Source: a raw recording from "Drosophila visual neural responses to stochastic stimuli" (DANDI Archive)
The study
The authors image the motion-detection circuit in the optic lobe of living fruit flies viewing visual stimuli. Direction-selective T4 (light edges) and T5 (dark edges) cells compare signals from neighbouring points in space. Ion channel expression was altered in single cell types to ask how input timing relates to speed tuning; other flies carry tetanus toxin, a synaptic block, in a chosen cell type such as CT1.

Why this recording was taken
One of many across genotypes; by its label (T4T5_GC6f_TNT) a genetic control, a female with the toxin transgene but no target cell type. T4 and T5 express GCaMP6f, brighter as calcium rises (two-photon, 930 nm). Left: fluorescence, fixed contrast. Right: dF/F against each pixel's 25th percentile in this clip, black -50.6% to white +637.2%, dim pixels damped. It covers 0-59.69 s, raw frames 1-780 of 12762, 4 averaged per frame (about 0.31 s; assumes 13 Hz, though a header says 3 Hz). Apparently already motion-corrected, so black margins or jumps may occur; 1 px smoothing. Scale, orientation and stimulus times are not recorded; stripes or uniform flicker are probably stray stimulus light. Not chosen for content; may be uneventful.

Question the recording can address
Does T4/T5 calcium change during this minute, and if so where, when and for how long?

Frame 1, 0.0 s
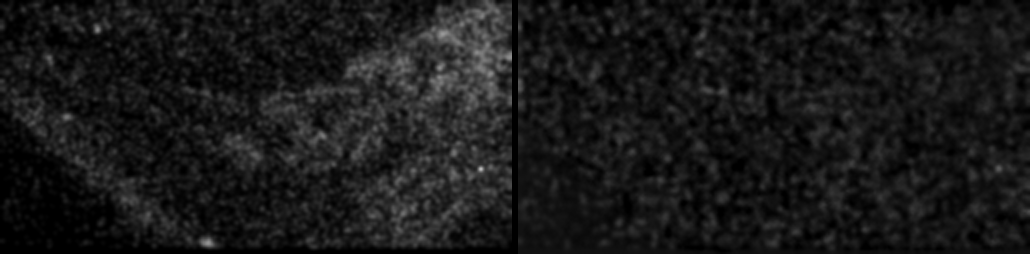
T4 and T5 are the fly's first strongly direction-selective neurons, and here they appear to be near resting calcium. T4 dendrites in the innermost medulla layer receive light-edge signals, and T5 dendrites in the first lobula layer receive dark-edge signals. Each cell compares inputs with different timing from neighbouring points in space, so that motion in its preferred direction depolarises it and opens voltage-gated calcium channels. The axons then sort by preferred direction into four lobula plate layers. Calcium binding brightens GCaMP6f, so the reporter follows this activity, smoothed over some hundreds of milliseconds. In this control the toxin has no target cell type, so inputs such as CT1 should still release transmitter, giving a reference for the silenced flies.

Resting GCaMP outlines a diffuse, brighter neuropil region with faint banding and a separate thin strip along the opposite tissue edge, with dim tissue between. These are probably different T4/T5 arbor compartments, but without a recorded orientation I cannot assign them to medulla, lobula or lobula plate. The dF/F map shows only fine grain near baseline; even the small paired bright patch in the close-up is weak and could be photon noise. No layer or group of terminals is clearly active yet.

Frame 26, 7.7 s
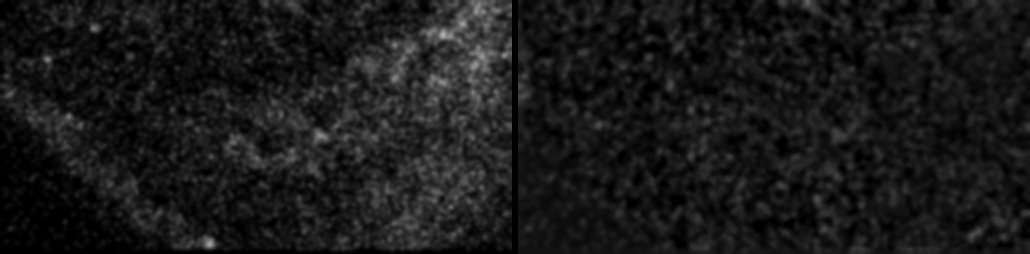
A small subset of T4/T5 arbors takes up calcium in a brief transient at the very start of this interval, then returns to baseline. GCaMP6f is already brightening at 0.3 s in two separate patches of the banded neuropil, one along its outer margin and one deeper, toward the opposite side of the band. Both peak at about 0.6 to 0.9 s, fall to about half by 1.2 s and are close to baseline by 2.5 s. A weaker rise spreads into the neighbouring banded neuropil at 0.6 s. Both patches also rise in dF/F and are much broader than the photon grain, while the thin strip and the near end of the band change little, which argues against tissue movement or stray light across the field.

A local rise fits a few columns or one directional group being depolarised enough to open calcium channels; calcium is then extruded and buffered, and GCaMP6f dims as it unbinds. The response may be the end of one that was already under way when the clip began. Whether the two patches are different layers, or what the fly saw, cannot be told here. From 2.5 to 7.7 s only noise-level fluctuation remains, so no sustained activity followed.

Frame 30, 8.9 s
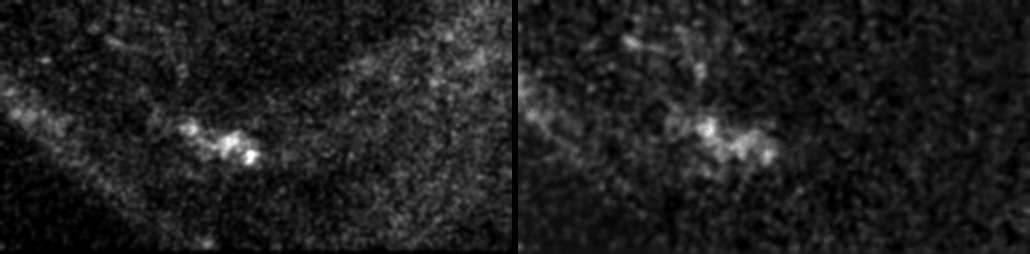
A group of neighbouring T4/T5 arbors is now strongly active, in a larger and longer event than the 1.2 s transient. Calcium is at baseline at 8.0 s, rises faintly at 8.3 s along a short stretch of layer at the near end of the banded neuropil, and climbs through 8.6 s into a cluster of bright clumps at 8.9 s, with dF/F up several-fold. The clumps probably contain terminals or dendrites of adjacent columns that keep receiving depolarising input, so calcium enters faster than it is cleared. The strongest dF/F seems to shift along the layer, as a moving edge crossing the retinotopic map might cause, but three frames cannot establish that.

A thin neurite and a small spot in the dim tissue brighten too, and so, more weakly, does the nearest end of the thin strip. Connected compartments of the same cells could explain this, though I cannot trace the links. The far banded neuropil stays quiet, which argues against stray light.

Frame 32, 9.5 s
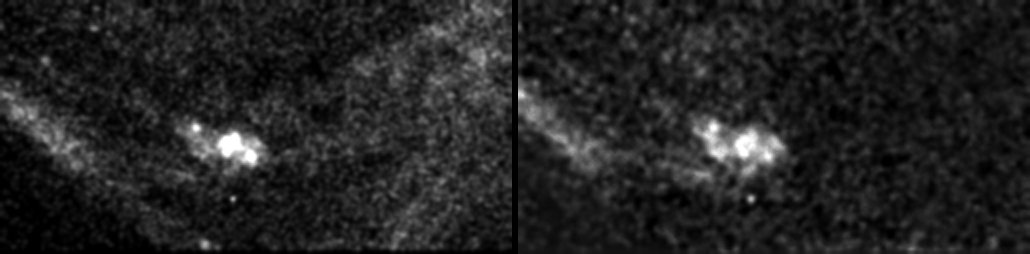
The active T4/T5 group is still gaining calcium, about a second after onset, so depolarising input probably continues and influx still exceeds clearance in most of it. The parts do not rise together. The clump that led at 8.9 s levels off from 9.2 s, the middle clumps are still climbing at 9.5 s and the far part has only begun to rise. A drive moving along the layer would produce this order, as would slower recruitment of the far columns; GCaMP6f's slow decay makes the two hard to tell apart at this stage.

The near end of the thin strip is clearly active, its dF/F extending over a longer stretch in each frame. It passed half of its rise at about 8.6 s, within a frame of the nearest part of the cluster, so the two start together instead of one following the other. A second compartment of the same cells, or a T4/T5 group sharing their drive, would do this.

At 9.5 s a fine process between the strip and the cluster also brightens. The thin neurite in the dim tissue fades, after a faint beaded process pointed from it toward the cluster at 9.2 s; thin processes can clear calcium quickly, but a small focus shift could also hide them. The far banded neuropil remains near baseline.

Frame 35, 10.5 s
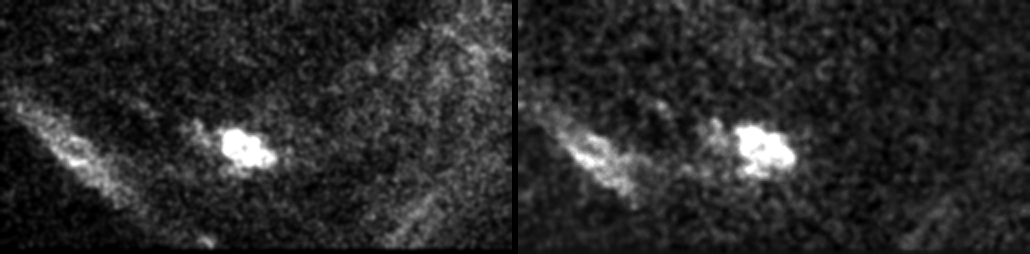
The active zone in the T4/T5 cluster is now shifting along the layer. The clump that led at 8.9 s stays high through 10.2 s and drops to little more than half its peak by 10.5 s, while the middle and far clumps fuse and reach the top of the dF/F scale. The first cells have probably lost much of their drive and are clearing calcium, as their neighbours still take it in.

The thin strip does the same: dF/F falls at the end that joined first and rises farther along it. Parallel progress in two compartments fits a moving edge crossing the retinotopic map, perhaps seen in different arbors of the same cells. A fixed bright spot below the cluster barely moves, which argues against tissue drift.

A second clue is in the light itself. The signal in the empty area beyond the tissue edge has nearly doubled since about 8 s; it probably reports stray stimulus light, so the screen is probably brightening while these cells respond. T4 cells respond to moving brightness increments and T5 to decrements (PMC5582866), so T4 is the likelier source, though nothing here labels it separately.

A streak in the far banded neuropil rises weakly from 9.8 s; the rest stays near baseline.

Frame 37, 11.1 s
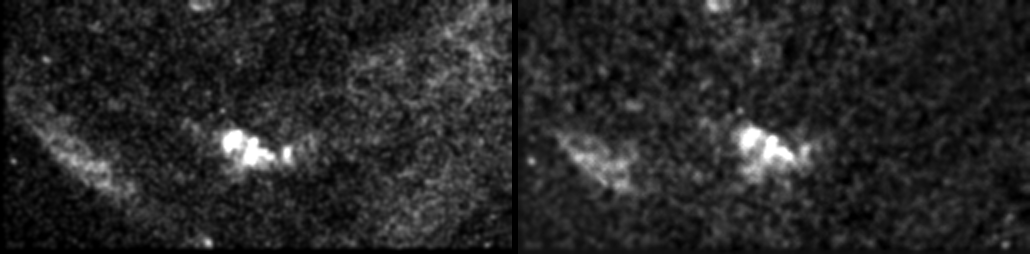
The T4/T5 group has passed its peak and is starting to clear calcium, probably because drive is weakening for the cells reached first. The cluster stays near the top of the dF/F scale through 10.8 s. By 11.1 s it has broken into separate clumps and its first-active end is down to about a quarter of its peak. A small spot just beyond the far end brightens strongly from 10.5 s and is still rising, as continued progress along the layer would predict. The thin strip also falls, keeping its remaining dF/F mainly in the part that joined later.

A fine, curved process runs between the strip and the cluster at 10.8 s, in dF/F too, in the same place as at 9.5 s. A faint line was already there while the cells rested before 8 s, so it is probably a real neurite that takes up calcium with them. This strengthens the idea that strip and cluster are connected compartments of the same cells, though at this resolution it could also be a bundle from several cells.

A patch at the upper tissue edge begins to rise at about 10.5 s and becomes bright at 11.1 s. The tissue shifts far too little to bring it in sideways, so it is probably another, later-driven group. The far banded streak fades, and most of that neuropil was not recruited.

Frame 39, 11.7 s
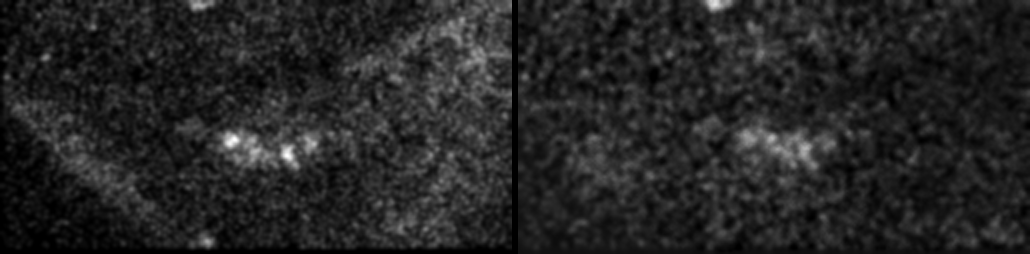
The T4/T5 group has probably lost most of its depolarising drive and is clearing calcium, but its cells do not stop together. The cluster drops from near the top of the dF/F scale at 11.1 s to a merged signal at 11.4 s and about a third of its peak at 11.7 s. The clump that led fell through half of its peak at about 10.6 s, nearly a second before the middle and far clumps, and the spot beyond the far end peaks only at 11.4 s. The remnant therefore lies farther along the layer than the response began, as an edge leaving these receptive fields in turn would produce. In the last cells the fall takes about half a second, within the range set by GCaMP6f's own calcium release, about 1 to 5 per second at 20 °C (PMC5138832), so influx may end quite abruptly.

The thin strip fades over the same frames, which again fits linked compartments or shared visual drive. Whole event: about 3.5 s so far.

The patch at the upper tissue edge peaks at 11.4 s and then begins to fall too. Its rise and decay look like one more late calcium response, with a focus change less likely. The far banded neuropil changes texture without a clear dF/F rise, so I do not read this as activity.

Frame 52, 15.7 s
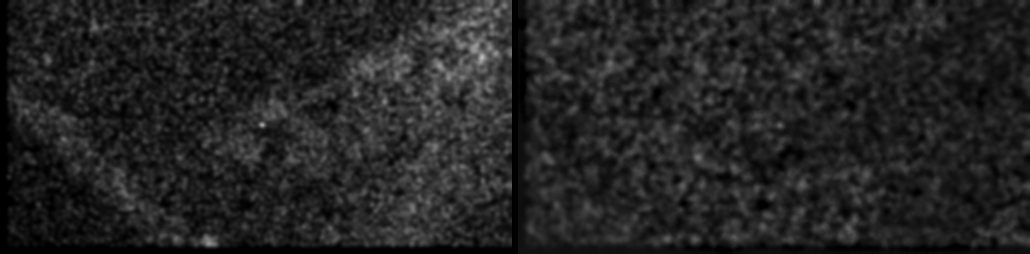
The T4/T5 group finishes clearing its calcium and then rests, although the light stays on. The cluster falls from the weak remnant at 11.7 s to about a tenth of its peak by 12.6 s and reaches baseline at about 13.5 s; the thin strip follows. The main event lasts about 4 s, with a small residue for another second that pumps and buffers probably clear.

Over the same seconds the signal beyond the tissue edge climbs to about three times its dark level, and stays there to the end of this interval. The tissue gains a similar uniform amount, so this is probably stray stimulus light and not calcium. If so, the cells responded while the screen was brightening and fell silent once it was steadily bright. Motion detectors behave this way: a change crossing the receptive field drives them, steady light does not.

Faint clumps remain where the cluster was, most clearly until 15.1 s, while dF/F there is flat. They are probably the same arbors at resting GCaMP6f brightness, which argues that the signal fell because calcium fell, not because the cells left focus. The patch at the upper tissue edge is also gone by about 12.9 s, and the far banded neuropil stays at baseline.

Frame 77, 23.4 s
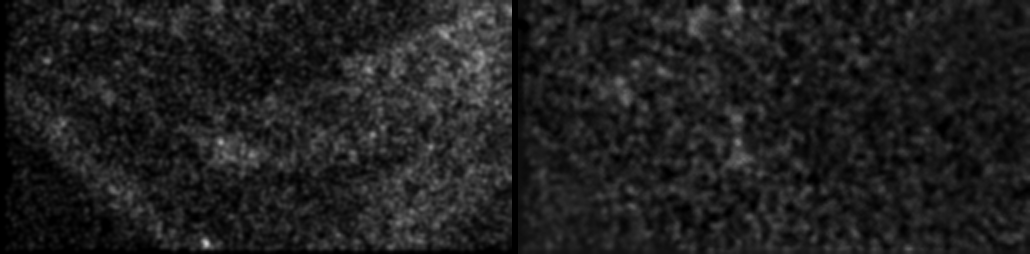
T4 and T5 stay at rest while the light stays bright, then a few arbors take up calcium as it dims. From 15.7 to about 22 s dF/F shows little beyond noise and the stray light holds its plateau, so about 6 s of steady brightness neither sustains nor restarts the response. Faint oblique lines along the thin strip at 18.2 and 19.7 s are not followed by any rise and are more likely noise or slight tissue shift than activity.

From about 22.5 s the signal beyond the tissue edge begins to fall, so the screen is probably darkening. At 23.1 s GCaMP6f brightens in a small clump at the near end of the banded neuropil, around where the 8.9 s cluster began, together with a patch in the dim tissue; at 23.4 s patches nearer the upper tissue edge also begin to rise. The far banded neuropil and thin strip do not join. This is far weaker than the 8.9 s event, but it spans several sites in consecutive frames, so renewed calcium entry is likelier than noise or a focus change. A falling brightness should favour T5, the dark-edge cell, although T5 cannot be identified here.

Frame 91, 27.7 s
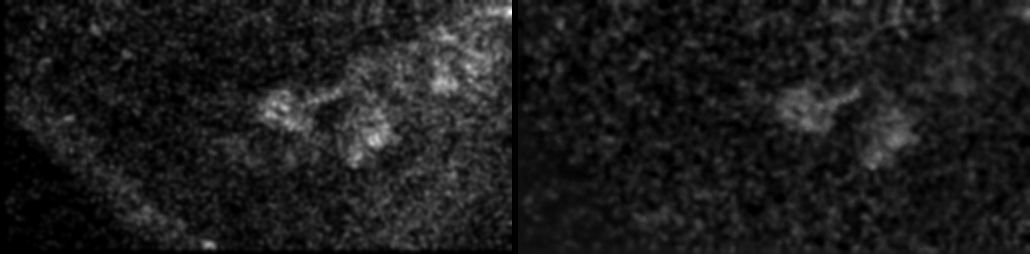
As the light reaches its dark level, a different group of T4/T5 arbors responds: the same sites that were active at 0.3 to 1.5 s. First the weak response of 23.4 s plays out. Its near-end clump fades by about 24.0 s, while the patch in the dim tissue nearer the upper edge rises until then. The signal beyond the tissue edge meanwhile falls to its floor by about 26 s, so the screen has probably gone dark.

Calcium then begins to rise at 26.2 s along the outer margin of the banded neuropil and deeper in it. By 27.1 s a row of clumps is active along the margin, together with a spot farther into the band, which peaks there and weakens. By 27.7 s the margin row is a broader cluster with a thin process, probably a neurite, and the deeper cluster is rising steeply across a quiet gap.

The return of activity to the same two sites shows that the first transient was a real response of a particular set of arbors. Their timing, just after the light has dimmed, makes dark-edge T5 cells a reasonable guess. The staggered order fits input reaching separate columns or layers in turn. The thin strip stays at baseline, so it does not join every response; these cells' other compartments may lie outside this plane.

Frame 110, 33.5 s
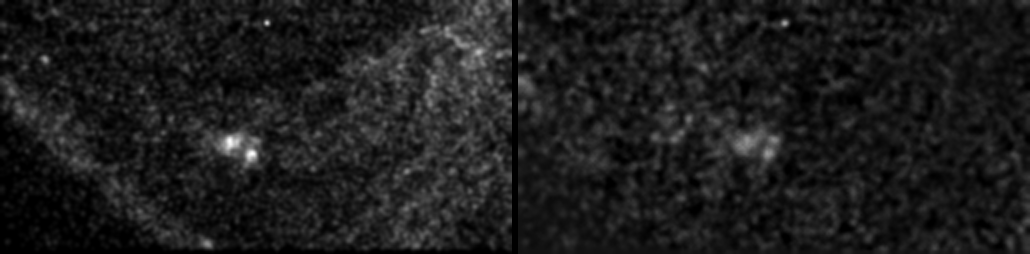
The second T4/T5 group peaks and clears its calcium, and about 3.5 s later the near-end group begins to respond again. The deep cluster peaks at 28.0 s and the outer one at 28.3 s; both are down to half by about 28.7 s and near baseline by 29.5 s, so this response lasted roughly 3 s, a little shorter and weaker than the 8.9 s event. The parallel decline suggests that drive to both ended at about the same time, despite their staggered onsets.

dF/F stays flat through 32.6 s while the stray light stays at its dark level, so steady darkness does not drive the cells either. From 32.9 s calcium rises in two or three compact clumps at the near end of the banded neuropil, around where the 8.9 s cluster began, and climbs in every frame to 33.5 s. This growth, from resting arbors that were already visible, favours calcium entry over tissue moving into focus. The near end of the thin strip and the dim tissue rise weakly with it, as at 8.3 s. The signal beyond the tissue edge is only just beginning to increase, so if a light edge is starting to cross the screen, these columns are among the first it reaches. The far banded neuropil remains quiet.

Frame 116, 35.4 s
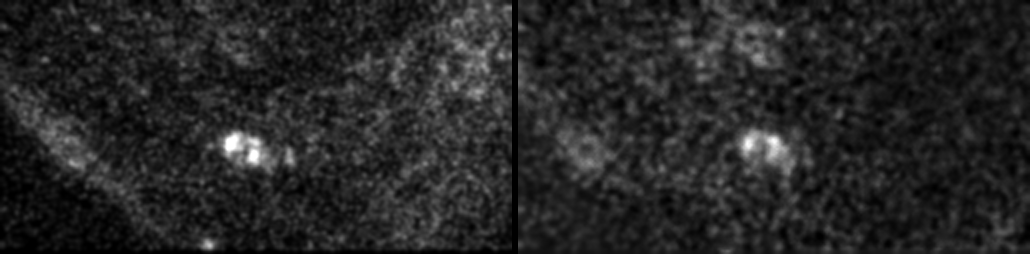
The small T4/T5 group holds raised calcium for about 2 s without spreading far, so depolarising input probably continues, with influx roughly balancing clearance. The same two or three clumps reach about half of their later height by 33.8 s, fluctuate around that plateau, then strengthen at 35.4 s, when a small neighbouring spot also brightens. The 8.9 s event climbed within a second and shifted along the layer; this one stays with the same arbors, as slower, weaker or more local drive would produce.

The thin strip keeps company from the start. Its dF/F is low but clearly raised from 33.5 s, holds a plateau of its own and steps up with the cluster at 35.4 s, so it does not come in later; its weaker signal is just harder to see. This fits linked arbors or shared drive. A diffuse patch in the dim tissue toward the upper edge also rises, from about 33.8 s, and peaks at about 35.1 s. It may be another group, or cell bodies and neurites of T4/T5 cells, since these cells have their somata in the cortex of the lobula plate (PMC6797552), but the tissue is not identified here.

The signal beyond the tissue edge is rising again, so the screen is probably brightening, as during the 8.9 s event. The far banded neuropil shows no clear dF/F rise.

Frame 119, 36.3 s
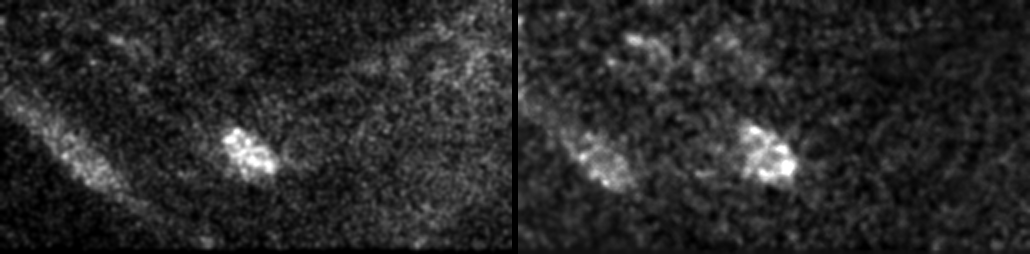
The small T4/T5 group leaves its plateau and recruits neighbouring arbors, so the 35.4 s view that this response stays with the same arbors was premature. The two leading clumps strengthen at 35.7 s, then merge into a broader patch by 36.0 s, and by 36.3 s the far end is strongly raised while the first clump remains raised too. Depolarising input is probably reaching adjacent columns, with the first cells still driven or slow to clear calcium.

The thin strip brightens in parallel, and its dF/F extends farther along it, as in the 8.9 s event. This strengthens the case for linked arbors or a shared retinotopic drive. The timing within the cluster differs, however: its main parts peak together at about 36.3 s, where at 8.9 s the peak moved along the layer for more than a second. In the dim tissue the order is even reversed. The patch nearer the upper edge peaks first, at about 35.1 s, and the one toward the strip follows at 36.3 s; in the earlier event the patch toward the strip led, at 8.6 s, and the other peaked near 11.4 s. A light change sweeping the other way across the visual field would reverse an order like this, though with two events that is still a guess.

The stray light keeps rising, and the far banded neuropil stays quiet.

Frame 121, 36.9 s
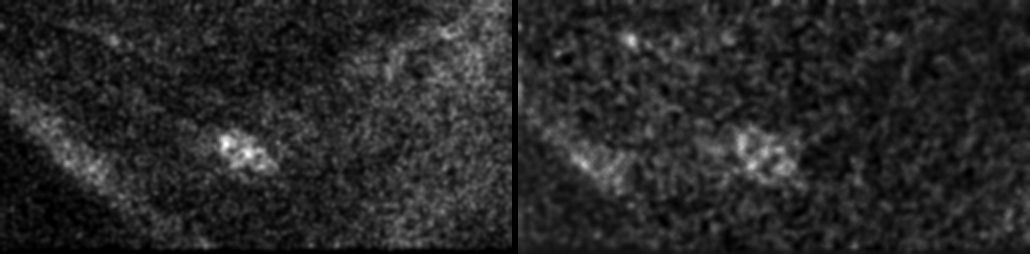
The T4/T5 group has passed its peak and is clearing calcium, so depolarising input has probably weakened. The whole cluster fades to a more even, moderate signal at 36.6 s and to little more than half of its peak by 36.9 s, when it has broken into clumps still well above baseline. The far clumps that were recruited last lose their calcium first, falling through half at about 36.8 s, while the clumps that led hold on longer. Activity does not move beyond the far end; it draws back toward where it began. The spread seen at 36.3 s was therefore brief, unlike the 8.9 s event, in which the leading clump faded first and activity ended at the far end.

The thin strip also weakens by 36.9 s, again in step with the cluster, which fits linked arbors or common drive. Its sharp dF/F line along one margin at 36.6 s probably reflects a slight sideways tissue shift, which is present at that moment. The dim-tissue activity shrinks mainly to one small spot, and the far banded neuropil shows no clear dF/F rise.

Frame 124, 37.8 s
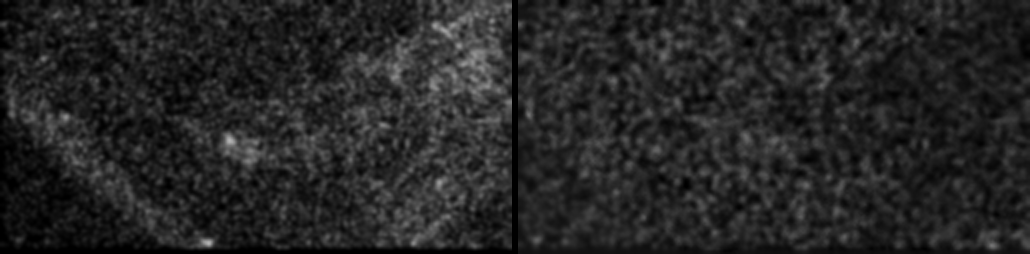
The T4/T5 group has nearly finished clearing its calcium, so depolarising input has probably stopped. The decline is not quite smooth: at 37.2 s the clump that led the response and the cluster's outer margin still hold moderate dF/F, then the cluster falls to about a quarter of its peak by 37.5 s and about a sixth by 37.8 s. A little residual drive to those first arbors could explain the brief hold. The small clump still visible in GCaMP6f at 37.8 s is brighter than the same arbors at rest, so it is probably a last trace of raised calcium, too weak to stand out in the dF/F map above the added stray light.

The response has lasted about 5 s since 32.9 s, longer than the 8.9 s event because of its plateau, and took roughly 1.5 s to fall from peak. Similar clearance in the same place fits pumps and buffers setting the end once influx stops.

The thin strip and the dim-tissue spot fade over the same frames, again consistent with linked arbors or shared drive. The strip's thin dF/F line at 37.5 s is probably slight tissue shift. The signal beyond the tissue edge is close to its bright plateau again, so the response ends as the light stops changing. The far banded neuropil shows no clear response.

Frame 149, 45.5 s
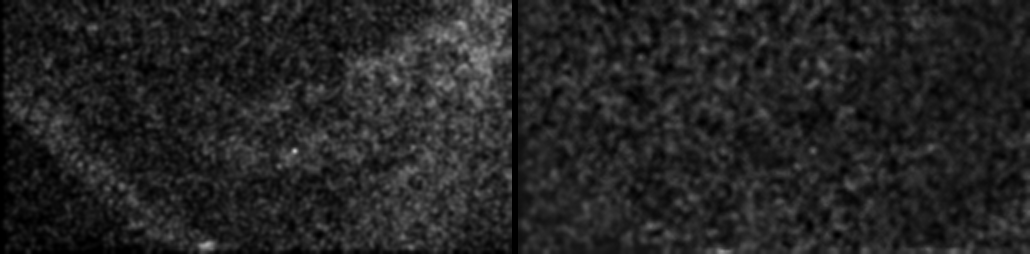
T4 and T5 lose their last raised calcium in the first second of this interval and then rest for about 7 s, although the light stays bright. The small clump seen at 37.8 s fades to the resting level by about 38.8 s, as clearance after the response would predict. After that dF/F stays at noise level in the near-end cluster, the thin strip and the far banded neuropil, with no rebound and no short transient in any frame.

The signal beyond the tissue edge holds its bright plateau for most of these seconds, as it did from about 13 to 22 s, and begins to fall near the end. Twice now the cells have responded while the light was rising and stayed silent once it was steady. Direction-selective cells need a change moving across neighbouring points, so steady brightness gives them little to compare. The responses so far also fall into a repeating order, near-end group with rising light and outer-margin group just after it has fallen, which points to a repeating stimulus more than to an intrinsic rhythm.

The pinpoint flashes at 41.8 and 45.5 s are much smaller than the earlier active clumps and each appears in only one frame, so they are probably detector noise.

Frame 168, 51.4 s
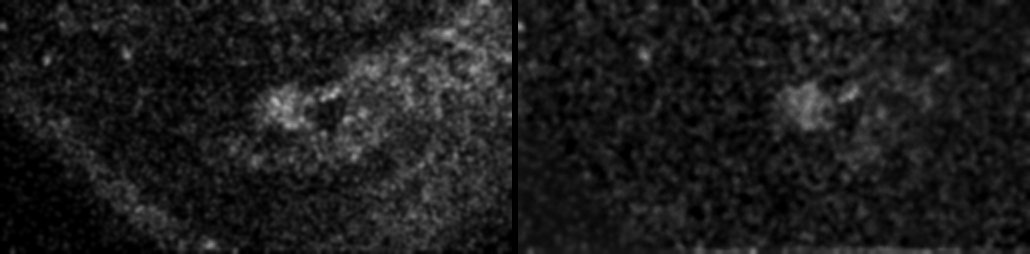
As the light dims, T4/T5 arbors respond twice: first weakly in the dim tissue and near-end group, then in the outer-margin group. The signal beyond the tissue edge falls from about 45.5 s to its dark floor near 50 s. From 47.1 s a patch in the dim tissue brightens and peaks at 48.0 s; a second patch, toward the strip, peaks at about 49.2 s and fades only slowly. Between them, at 48.6 s, a compact clump at the near end of the banded neuropil is weakly active, where the 23.1 s rise occurred. The thin strip stays at baseline. The patch that leads is the one nearer the upper edge, whereas at 23.1 s the side toward the strip led, so the order may again be reversed.

From 50.5 s calcium rises along the outer margin of the banded neuropil and deeper in it, and by 51.4 s a rounded patch on the margin has moderate dF/F. This is the same site as at 0.3 to 1.5 s and 26 to 29 s. The dark gap beside it was there then too: it is quiet tissue outlined by active arbors, and it does not darken. The image shifts far too little to produce a patch of this size, so this is calcium entry and not tissue moving into focus. The deeper cluster is weaker this time.

Dimming light fits a dark edge and therefore T5, but only as a guess.

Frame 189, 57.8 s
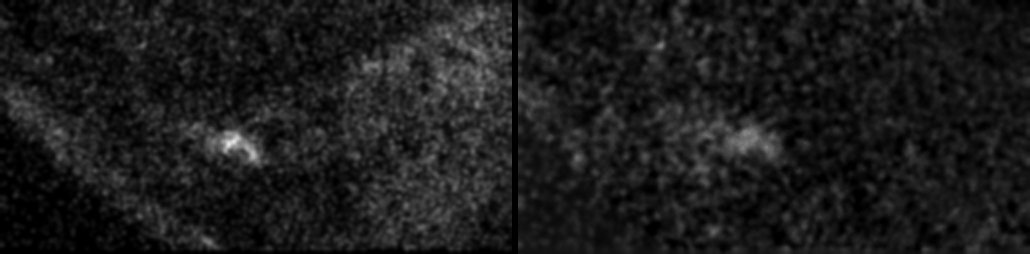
The outer-margin T4/T5 group completes its response, the cells rest for about 3 s, and then the near-end group starts another. After 51.4 s the patch on the outer margin stays active while its shape changes, from a rounded patch to an oblique row of brighter spots at 52.3 s; it dims and rises again to about half its peak near 53 s and is at baseline by 53.8 s. At about 3 s, this matches the length of the 27 s response at the same site. The changing shape probably reflects different arbors of the group being active in turn. dF/F then stays flat through 56.6 s, with the stray light at its dark floor.

From 57.2 s calcium rises again at the near end of the banded neuropil, and by 57.8 s GCaMP6f is bright in a compact, arched clump where the 8.3 and 32.9 s responses began, so some of the same columns are probably driven again. The nearest end of the thin strip is already well raised, together with a diffuse rise in the dim tissue toward it, so strip and cluster again start together. The three onsets are about 24 to 25 s apart, which fits one repeating stimulus. The far banded neuropil stays quiet, arguing against stray light as the cause.

